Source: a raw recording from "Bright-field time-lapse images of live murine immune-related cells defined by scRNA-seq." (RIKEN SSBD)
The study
The depositors filmed single live mouse cells in bright field, then isolated each with an automated cell picker and profiled it by single-cell RNA sequencing, which gave its type. One set covers three cell lines (T cell, leukemia, hematopoietic progenitor), apparently imaged as a mixture (inferred from the file name); another covers primary blood CD4+ T, CD8+ T and B cells.

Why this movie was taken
It is one of many recordings in a collection pairing label-free images with sequencing-defined cell types. This cell was assigned to the T cell line. Greyscale transmitted light, Nikon Ti2-E inverted microscope, 20x objective, one focal plane; there is no reporter, and brightness is optical contrast that depends on focus. 30 frames, 1 min apart, 0 to 29 min. The field is a 32 x 32 µm crop, enlarged 4x (0.08 µm per pixel as shown), with fixed contrast and no frames dropped or averaged. The crop appears re-centred on the cell in each frame (inferred), so travel across the dish cannot be read. No treatment is recorded; medium, temperature and substrate are unknown. It was not chosen for any event and may be uneventful.

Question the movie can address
What do the cell's outline, size and internal texture look like over 29 min, and do they change?

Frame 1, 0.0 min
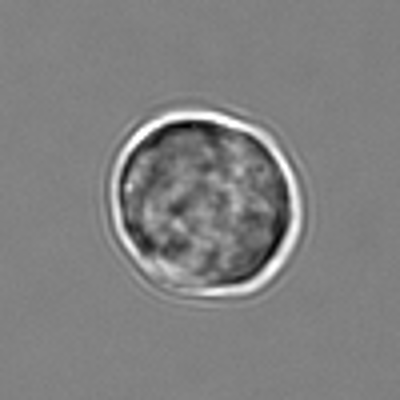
A single cultured mouse T-lineage cell sits in suspension or only loosely attached, keeping the rounded shape that lymphoid cells hold when nothing makes them spread or polarise. Its cortex, a thin actomyosin layer under the plasma membrane, pulls the surface toward a sphere. In other lymphocytes, local loosening of that cortex or new actin assembly produces blebs, ruffles or a leading edge within seconds to minutes, so one frame per minute should catch slow shape changes but blur fast ones.

The cell is about 13–14 µm across, larger than a resting blood T cell (roughly 6–8 µm) and in keeping with a growing line. Its membrane is continuous and sharply refractile, with no long protrusion or uropod, so it looks intact and unpolarised. The cortex is not perfectly even: the outline has flattened stretches and blunt corners, and along one lower flank the dark inner margin gives way to a paler strip, perhaps a shallow bulge or thin lamella, though tilt or focus could also explain it.

The interior is mottled, probably by nucleus, mitochondria and vesicles overlapping in one focal plane; no nuclear boundary can be traced, and I see no clear mitotic plate or furrow. The recording asks whether this outline, size and texture hold over 29 minutes.

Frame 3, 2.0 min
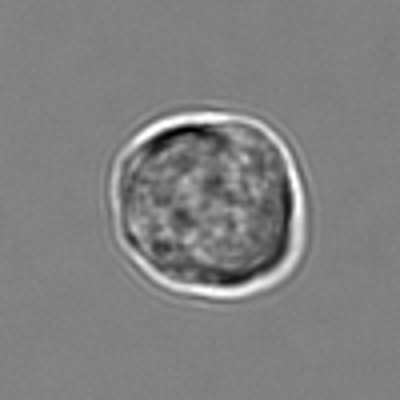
The T cell is reshaping its surface locally while keeping its overall size: the outline is close to circular at 1 min, then by 2 min it has blunt corners, a flatter flank and a rounded shoulder on the upper right, with only about 2% change in mean diameter. Cortical actomyosin probably tightens in some stretches and yields in others, so internal pressure pushes out broad, shallow bulges. The shoulder begins to yield by 1 min, when the dark inner margin breaks off beside it, and is palest at 2 min, as it might be where cytoplasm fills a low bulge, although tilt or focus could contribute.

The pale zone on the lower flank, noted at the start, narrows by 1 min and is gone by 2 min, when a dark inner margin lines that side, so it was a passing state of the edge rather than a fixed structure. A pair of dark inclusions near that flank seems to stay in roughly the same place, which argues against large in-plane rotation as the cause, while the finer mottling rearranges, as expected if organelles move or shift through focus. No side has become a stable front or uropod.

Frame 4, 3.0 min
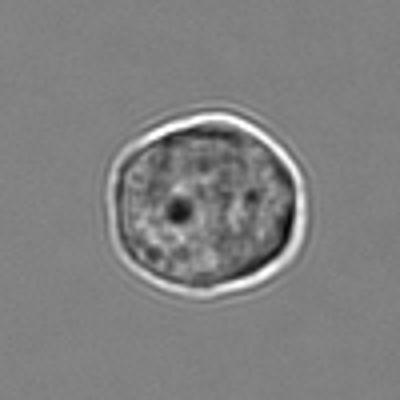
The T cell keeps remodelling its surface without settling on a front. Within a minute the broad upper-right shoulder flattens into a slanting edge and a blunt peak forms at the top, where a shallow grey cap separates the dark inner margin from the membrane. That fits cytoplasm filling a low bulge as the cortex relaxes there and tightens along the flanks, although tilt could give a similar edge. Overall size barely changes, so the cell is probably redistributing its contents rather than swelling.

Inside, a compact dark body about 2 µm across now stands out left of centre, with a smaller one on the opposite side. The larger lies almost exactly where a fainter dark patch sat at 2 min, so it has probably moved into better focus rather than formed anew. It could be a nucleolus, lipid droplet or large vesicle; without a label or visible nuclear edge I cannot choose. The paired inclusions near the lower flank persist, slightly shifted, again arguing against large in-plane rotation.

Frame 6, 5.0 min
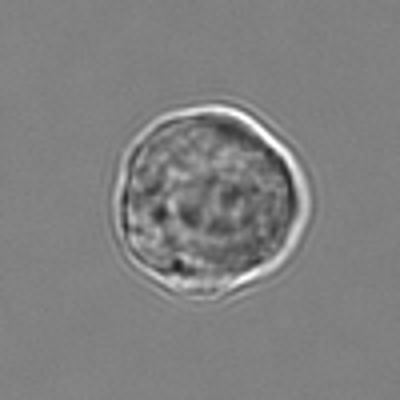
The T cell opens a new shallow protrusion on its lower side between 4 and 5 min. A clear strip roughly 4–5 µm wide now lies outside the mottled cytoplasm, bounded by a thin, weakly refractile membrane. The cortex there has probably weakened or let go of the membrane, so internal pressure pushed organelle-poor cytoplasm outward as a low bleb. A thin actin-driven lamella lying out of the focal plane would look similar. A pale strip marked a lower flank at the start too, so this side may yield repeatedly. Meanwhile the grey cap at the top disappears by 4 min, and overall size barely changes.

The large dark body fades within a minute; the smaller spot left of centre may be the same body, shifted and defocused, or another. The paired inclusions can no longer be followed confidently, so my earlier argument against rotation is weaker now. A smoother central zone with dark patches at 5 min could be the nucleus with nucleoli or dense chromatin, but I cannot trace its boundary.

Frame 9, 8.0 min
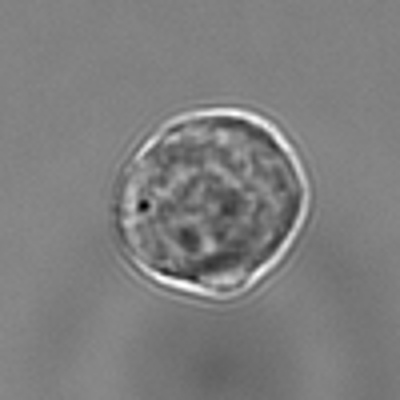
The T cell holds its lower protrusion for several minutes rather than retracting it within one frame interval. The clear strip is a broad bulge at 6 min, narrows to a blunt point by 7 min, and at 8 min forms a pocket about 3–4 µm wide. Blebs in other cells typically expand for 10–30 s and retract over one to two minutes (PMC4632591), so this could be repeated blebbing at a weak stretch of cortex or a small actin-supported lamella. The dark band behind the pocket could be cortex or packed cytoplasm, but focus may create it too.

A second pale zone lines the left flank and upper left at 7 min and the left flank at 8 min, where the membrane refracts weakly, probably another yielding stretch. A shallow dent at the top at 7 min has smoothed out. With two sides active and size nearly constant, no single front is established.

Centrally, dark patches recur in roughly similar places, strengthening the reading of a nucleus with nucleoli or dense chromatin. The sharp 1 µm body beside the left flank at 8 min lies within about 0.5 µm of a softer dark body at 6 min, so it is probably the same vesicle or lipid droplet coming into focus.

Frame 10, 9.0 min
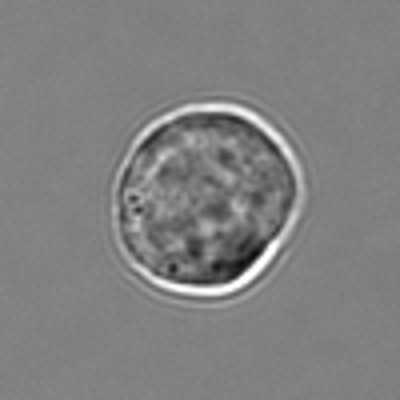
The T cell withdraws both yielding stretches within this minute and returns to a nearly continuous, taut outline. The lower pocket, present in varying form since 5 min, is gone, and mottled cytoplasm now reaches the membrane there. In blebs of other cells, actin reassembles under the bare membrane and myosin II pulls it back, and a cortex acting in that way could have closed this pocket. The adjoining lower-right flank was already nearly straight at 8 min; what is new is its strong refraction and the thick dark band behind it. That band could be cytoplasm packed against the flank, or the effect of a tilted or refocused edge, so it does not by itself show that the flank has just contracted.

The left flank has also regained a dark inner margin, so its pale zone was transient. The projected outline gains about 5% in area as its edge sharpens, which a change of tilt or focus could produce, and no front has formed.

Beside that flank, two smaller dark bodies lie where one sat at 8 min. They may be neighbouring vesicles or lipid droplets that had overlapped; fission cannot be established. Two of the central dark patches persist roughly in place, still compatible with a nucleus.

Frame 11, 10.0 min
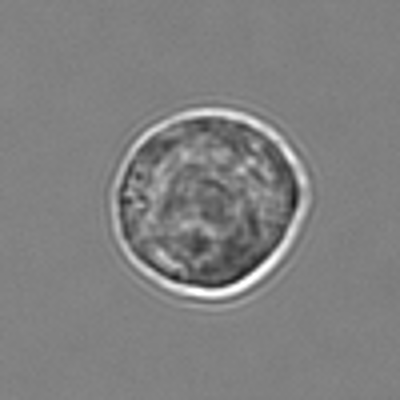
The T cell eases the tension it had built along its lower-right flank and keeps both earlier protrusions closed. That flank is still fairly straight, but its strong refraction and the thick dark band behind it have faded. The contracted cortex there has probably relaxed, or the packed cytoplasm has spread out again, although a small focus shift would also soften the band. The right side now comes to a blunt corner with a dark inner margin and no clear pocket, so this looks like a bend between two taut stretches rather than a new bleb. Size is nearly unchanged.

The cytoplasm rearranges more than the outline. Beside the left flank, three small dark bodies lie where two were, which favours a cluster of vesicles or droplets moving through focus over fission of one. A curved dark line now crosses the centre. It could be a nuclear fold or the edge of a nucleolus, but it does not trace a full nuclear boundary. The dark patch below centre persists almost in place, so the whole interior has probably not turned far.

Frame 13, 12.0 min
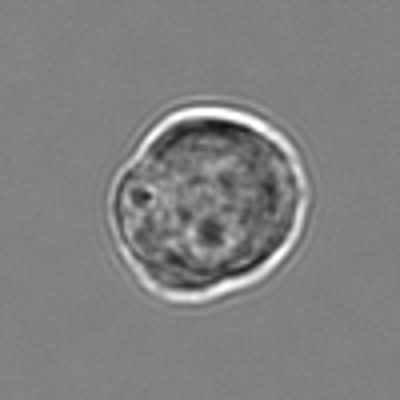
The T cell shifts from a nearly smooth outline to a lobed one, mostly between 11 and 12 min. At 11 min the blunt right corner has rounded off while the upper-left and lower-right flanks flatten. By 12 min both flanks are dented, setting off low lobes on the left and lower side. Cortical actomyosin is probably tightening at the dents and across the top, where refraction and the dark inner band strengthen, and pushing cytoplasm into softer stretches; focus may exaggerate that band. A dark arc crosses the base of the lower lobe, as a cortex left behind by a bleb might, but an internal membrane or organelle edge could look the same. The dents do not form a furrow around the middle, and size barely changes.

The vesicles or droplets on the left now appear as one compact body about 2 µm inside the membrane. The central curved line has faded, while the dark patch below centre persists and sharpens, keeping a nucleolus possible.

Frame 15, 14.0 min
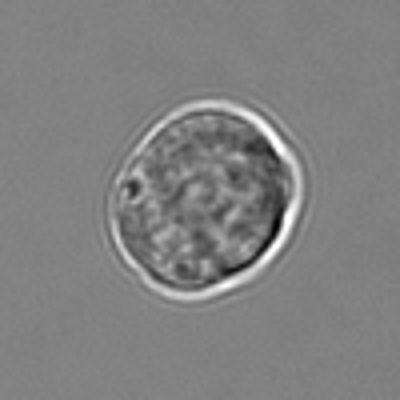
The T cell draws in its dents but does not round up; instead it stretches along a diagonal from lower left to upper right. By 13 min the upper-left and lower-right dents have become straight flanks, and the dark arc behind the lower lobe is gone, as if the cortex had taken the lobes back. With those two opposite flanks still flat, the cell is about 15% longer than wide at 13 min and still about 13% longer at 14 min, against about 11% at 12 min. Tension along the two flat sides could squeeze it into this shape, though a tilted cell would also look longer one way.

The top stays strongly refractile with a thick dark inner band until 13 min, then loses both by 14 min, while the lower-right flank keeps its band, which now reaches farther up the right side. A shift in cortical contraction or in cell tilt could produce such opposite changes. At the right corner there is now a thin, pale cap, perhaps a low bleb.

The compact vesicle or droplet on the left now lies closer to the membrane. The dark patch below centre blurs and shifts by about 1 µm, weakening its reading as a fixed nucleolus, while a curved line reappears centrally. Projected area is nearly constant.

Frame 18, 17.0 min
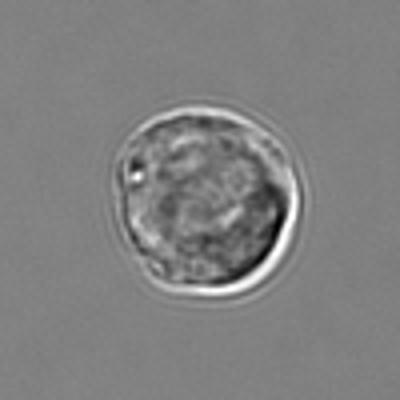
The T cell now rounds up from its stretched shape and yields at a new place, its upper-right side. At 15 min it is still angular and about 10% longer than wide, with a dent at the upper left, and the pale cap at the right corner has gone. By 16 min the dent has eased and the upper-right flank has lost its dark band, and by 17 min a pale crescent about 5 µm long lies there outside a dark arc, with the cell only about 5% longer than wide. Probably the membrane has bulged away from the cortex as a low bleb. The crescent holds a few small granules, so it isn't purely organelle-free fluid, and an out-of-focus fold could mimic it. Most of the shrinkage comes between 15 and 16 min, when the projected outline loses roughly 5–10% of its area and the left edge is thin and weakly refractile; rounding, tilt or a change in focus could explain it without loss of volume.

The lower-right flank keeps its dark band but now curves outward, so such a band does not by itself mark a contracting stretch; a steeper or tilted edge may explain it.

On the left, a dark body, indistinct at 15 min, returns with a bright neighbour. These are probably vesicles or droplets at different heights, and their relative position shifts by 17 min.

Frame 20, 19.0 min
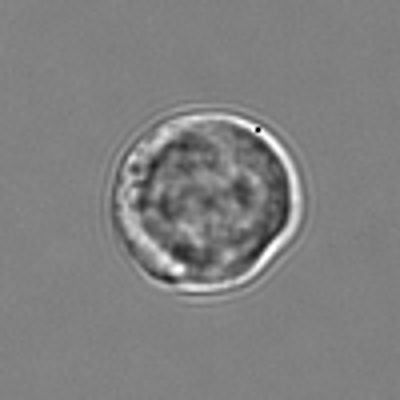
The T cell closes its upper-right bulge, and a pale zone opens along most of its left side, the broadest so far. By 18 min the upper-right crescent is gone and the outline there is smooth. Between 18 and 19 min a pale rim about 2 µm wide opens from the upper-left to the lower-left flank, inside a thin, weakly refractile membrane and outside a dark arc. Meanwhile the lower-right flank, convex at 17 min, flattens and then dents. Contraction there may push cytoplasm toward a softer cortex on the left, but the cell becomes about 5% shorter from top to bottom without a clear outward bulge on the left, so the rim is not simply a bleb. The flank's dark band thins as the dent forms, further evidence that the band is a poor guide to contraction.

The rim contains small granules, so it could also be peripheral cytoplasm, with the arc marking the edge of a large nucleus rather than a detached cortex; tilt or refocusing might expose either. The bright and dark bodies on the left rearrange too much for me to follow each one.

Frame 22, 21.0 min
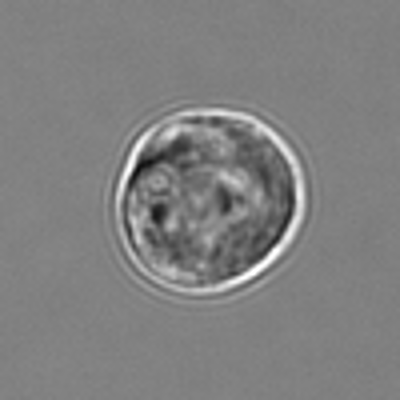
The T cell relieves its lower-right dent and closes its pale rim, returning to a smooth, rounded outline within two minutes. At 20 min the dent has eased to a flat stretch, while a new indentation appears at the upper left and the rim extends across the top and along the lower side. That spread makes one local bleb less likely, and favours peripheral cytoplasm seen around a large nucleus, perhaps with several low bulges. By 21 min the membrane is sharply refractile over most of its length, though still thin at the lower left, and the rim persists only in patches. The projected outline regains roughly 6% in area, more likely by a change in tilt, flattening or focus than by swelling so fast.

Near the former upper-left indentation, a dark curved line about 4–5 µm long now runs inward from the edge. It may be a surface fold left as the dent closed, or the border of an overlapping lobe.

Below it lie a ringed body and a compact dark one, probably vesicles or droplets at different heights, since defocus alone can produce rings. The central dark patch sharpens, but I cannot identify it as a nucleolus.

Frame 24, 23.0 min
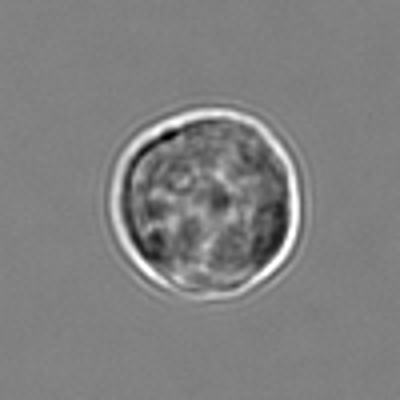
The T cell rounds up fully, then yields again on its lower side. By 22 min its outline is nearly circular and strongly refractile all round, and the dark line running inward from the upper left has gone, which favours a transient surface fold or lobe border over a lasting internal structure. By 23 min the upper-left and upper-right flanks flatten, and a shallow bulge about 6 µm wide forms below, with a thinner, weaker edge and pale cytoplasm behind it. Cortical tension is probably uneven again, pushing cytoplasm toward a soft stretch; tilt could contribute. This side also yielded at 5–8 min, but the intervening shape changes prevent me from saying it is the same patch of cortex. Overall size is nearly constant.

What looks like the same ringed body shifts inward by about 1 µm per minute, while the central dark patch stays almost in place. That argues against simple in-plane rotation and suggests vesicle or droplet movement, or rolling that carries bodies at different depths unequally.

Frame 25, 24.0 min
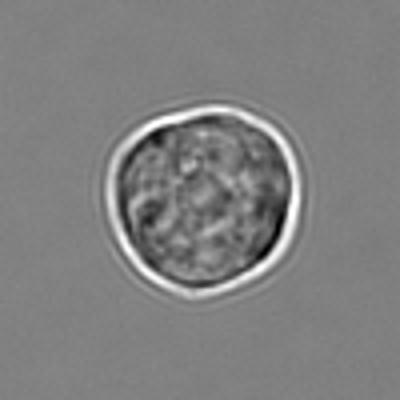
The T cell closes its lower bulge within a minute, and its surface tightens elsewhere. The lower edge regains a strongly refractile membrane with a dark inner margin and now ends in a blunt point, while the lower-right flank straightens. As in earlier rounds, the cortex has probably drawn the bulge back in. The upper-left flank changes from flat to slightly dented, leaving a low peak at the top, and the left side bows out a little. With overall size nearly constant, cytoplasm is probably being redistributed, and no front persists.

Inside, what is probably the same ringed body moves about 1.3 µm, mainly toward the top, and appears as a bright spot with a partial dark rim. The two dark bodies on the left are replaced by one comma-shaped cluster, and the central dark patch shrinks and fades without leaving its place by more than about 0.5 µm. Finer granules appear throughout, so the cell may have rolled or shifted in focus. That alone could fade the patch, so its fading does not decide whether it is a nucleolus.

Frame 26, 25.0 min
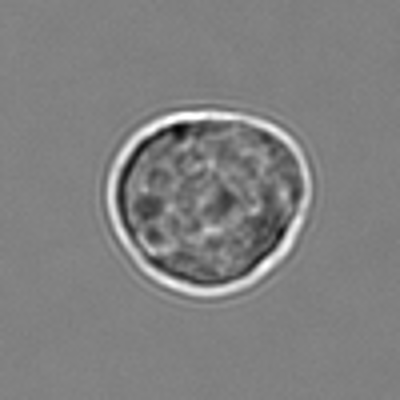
The T cell bulges toward its right side while drawing in at top and bottom, becoming a slightly wide oval. It widens by roughly 6% and shortens by about 4%, leaving its projected area almost unchanged, so it is probably redistributing cytoplasm rather than swelling. The upper-left dent, top peak and lower point all smooth out, while the lower-right flank goes from nearly straight to flat or slightly dented. Contraction there, beside a softer stretch of cortex, could push out the right shoulder, where the membrane refracts more weakly; a small roll could also alter the outline. A dark spot on the inner margin slides about 14° from the upper left toward the top, which fits a slight in-plane turn. The bulge is broad and filled with mottled cytoplasm, unlike the clear pockets seen at 5–8 min.

The comma-shaped cluster on the left resolves into two dark bodies, about 2 and 1.3 µm across, probably vesicles or droplets. The central dark patch darkens again almost in place, so its fading at 24 min was probably a matter of focus, and a nucleolus remains possible.

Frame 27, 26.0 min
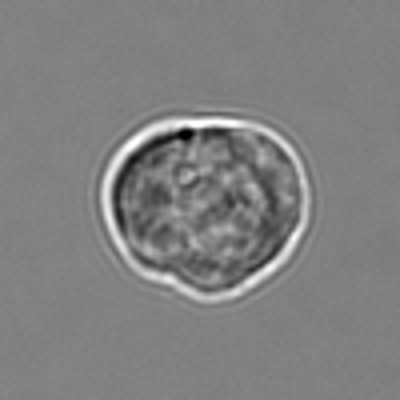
The T cell leaves its smooth oval and becomes lobed again. A new dent, less than 1 µm deep, forms on the lower-left flank and sets off a low, blunt lobe below, while the lower-right dent eases to a nearly straight edge. Contraction has probably moved from one flank to the other, squeezing cytoplasm into the lower side, which has yielded before; overall size barely changes. The top also flattens, with a slight notch beside a compact dark spot already present more faintly at 25 min. The notch and the new dent lie roughly opposite each other, but both are too shallow to call a division furrow.

On the right, a dark arc about 6 µm long now separates a granular pale rim from the interior. As at 19 min, it could be a nuclear edge or a cortex left behind by a broad bulge.

The ringed body persists, whereas the dark bodies on the left blur and the central patch breaks into smaller spots, so focus or a slight roll probably contributes.

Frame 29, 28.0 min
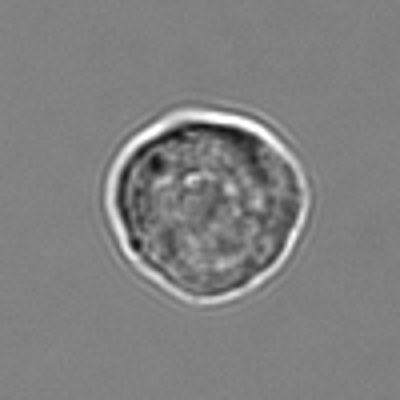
The T cell smooths out its lower-left dent and then rounds up from a wide oval, without enlarging appreciably. By 27 min the dent is a straight flank running to a blunt lower point, and a pale granular cap bulges at the upper-right shoulder. By 28 min the lower point has blunted and the cap has largely drawn in, while a shallow dent at the upper left sets off a low peak at the top. The cell becomes about 3% narrower and 5% taller, so cortical tension has probably shifted again and redistributed cytoplasm, though a small roll could contribute. The dent and top notch did not deepen, further evidence against a division furrow.

The ringed body stays within about 1 µm of its place, arguing against a large turn. The dark spot at the top merges into the inner margin, then two dark spots appear along the left side; any of these may be vesicles or droplets, but I cannot link them. The right-hand arc breaks up, weakening its reading as a stable nuclear edge, and the central dark patch gives way to a smoother zone.

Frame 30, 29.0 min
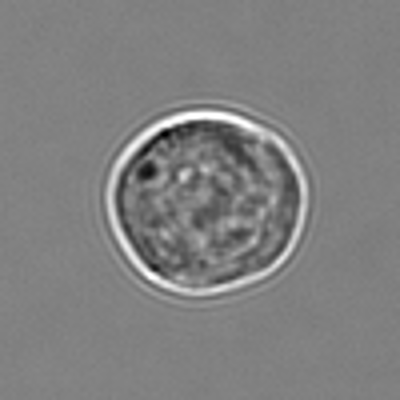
The T cell smooths its left side and flattens along its lower-right flank, ending the recording still changing shape. The top peak, upper-left dent and lower point are gone; the lower-right flank is now nearly straight, without a true dent, and a small notch with a weaker edge appears at the upper right. The outline shortens by about 4% at nearly constant width, so the cortex has probably redistributed cytoplasm, partly out of plane, rather than losing volume.

The dark body at the upper left sharpens and shifts about 1 µm toward the lower left, while the bright spot, probably the ringed body, moves left. Both fit an in-plane turn of roughly 10°, and the texture as a whole matches best after a turn of about the same size, though independent vesicle or droplet movement cannot be excluded for either body alone. A pale curved line now bounds a rim on the lower right, perhaps a nuclear border or an organelle edge.

Across 29 minutes, the cell repeatedly bulges and rounds up without sustained growth, a lasting front or a division furrow.

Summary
A lymphoid cell in suspension stays round because its actomyosin cortex holds the membrane against internal pressure. In other cells, uneven cortical tension drives cytoplasm into softer stretches, and that probably happened here. This T cell, about 13–15 µm across, stayed intact and reshaped itself repeatedly. A lower protrusion opened between 4 and 5 min, persisted in changing form through 8 min and closed by 9 min. Lobes and shallow dents appeared at 12 min; the dents straightened by 13 min, but the cell was then drawn out along one diagonal, about 15% longer than wide, and rounded up only by 16–18 min. An upper-right crescent appeared at 17 min and a broad left rim at 19 min; the outline was nearly circular by 22–23 min. Bulges or lobes returned below at 23 min, on the right at 25 min and below again at 26 min, and the cell ended as a wide oval at 29 min. Most changes reversed within one to four minutes. A slower asymmetry lay beneath them: the left edge was thin and weakly refractile through most of 2–20 min while the lower-right edge stayed strong. No lasting front, uropod or division furrow formed. Three other recordings of this T cell line show similar passing lobes and dents, so the behaviour looks ordinary for the line.

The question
The movie answers this partly. Outline clearly changed: compare the flattened lower-left flank at 0 min, lower pocket at 8 min, diagonal stretch at 13 min, upper-right crescent at 17 min, pointed lower side at 24 min and oval at 29 min. Projected size varied without a steady trend: area was smallest at about 16–20 min and larger around 27 min by roughly 12–15%, or 6–7% in diameter, and 24 and 29 min were only a few percent above 0 min by the edge of the bright membrane ring. Edge refraction, flattening and tilt prevent reading this as volume change. Texture stayed mottled while its details rearranged; turns of about 10° in plane fit some intervals, such as 28–29 min, but one focal plane cannot separate organelle movement from rolling or refocusing. Cortical tension, nuclear position and inclusion identity remain unresolved.

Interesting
1. The lower side yielded at 0, 5–8, 23 and 26 min, while the lower-right flank flattened or dented at 8–9, 12–14, 19, 25 and 29 min, and the left edge stayed weak for many minutes. This could mean a weak polarity or lasting cortical difference, or simply a tilted cell. Confidence is low, because rolling may bring different cortex there. Surface landmarks with live actin and myosin reporters in 3D would test it.

2. The lower protrusion outlasted typical blebs, which grow in 10–30 s and retract in one to two minutes (PMC4632591), so it may be repeated blebbing or an actin-supported lamella. Primary T cells normally favour lamellipodia and switch to blebs when Arp2/3 is reduced (PMC7028084). The protrusion's presence is fairly certain, its mechanism is not. A blurred shadow beyond that side, seen only at 8 min, could be a floating neighbour. Seconds-scale imaging with membrane and F-actin markers, plus myosin and Arp2/3 inhibition, could separate these.

3. Compact dark or bright bodies recur about 5–6 µm left of centre in most frames from 6 to 19 min, drifting from the left side toward the upper left, and a dark one lies at the upper left at 29 min. The early ones are probably one cluster coming in and out of focus, which argues against a large in-plane turn in that period; the late one cannot be linked to it. They could be lipid droplets or vesicles. Neutral-lipid and lysosome dyes with z-stacks would identify them.

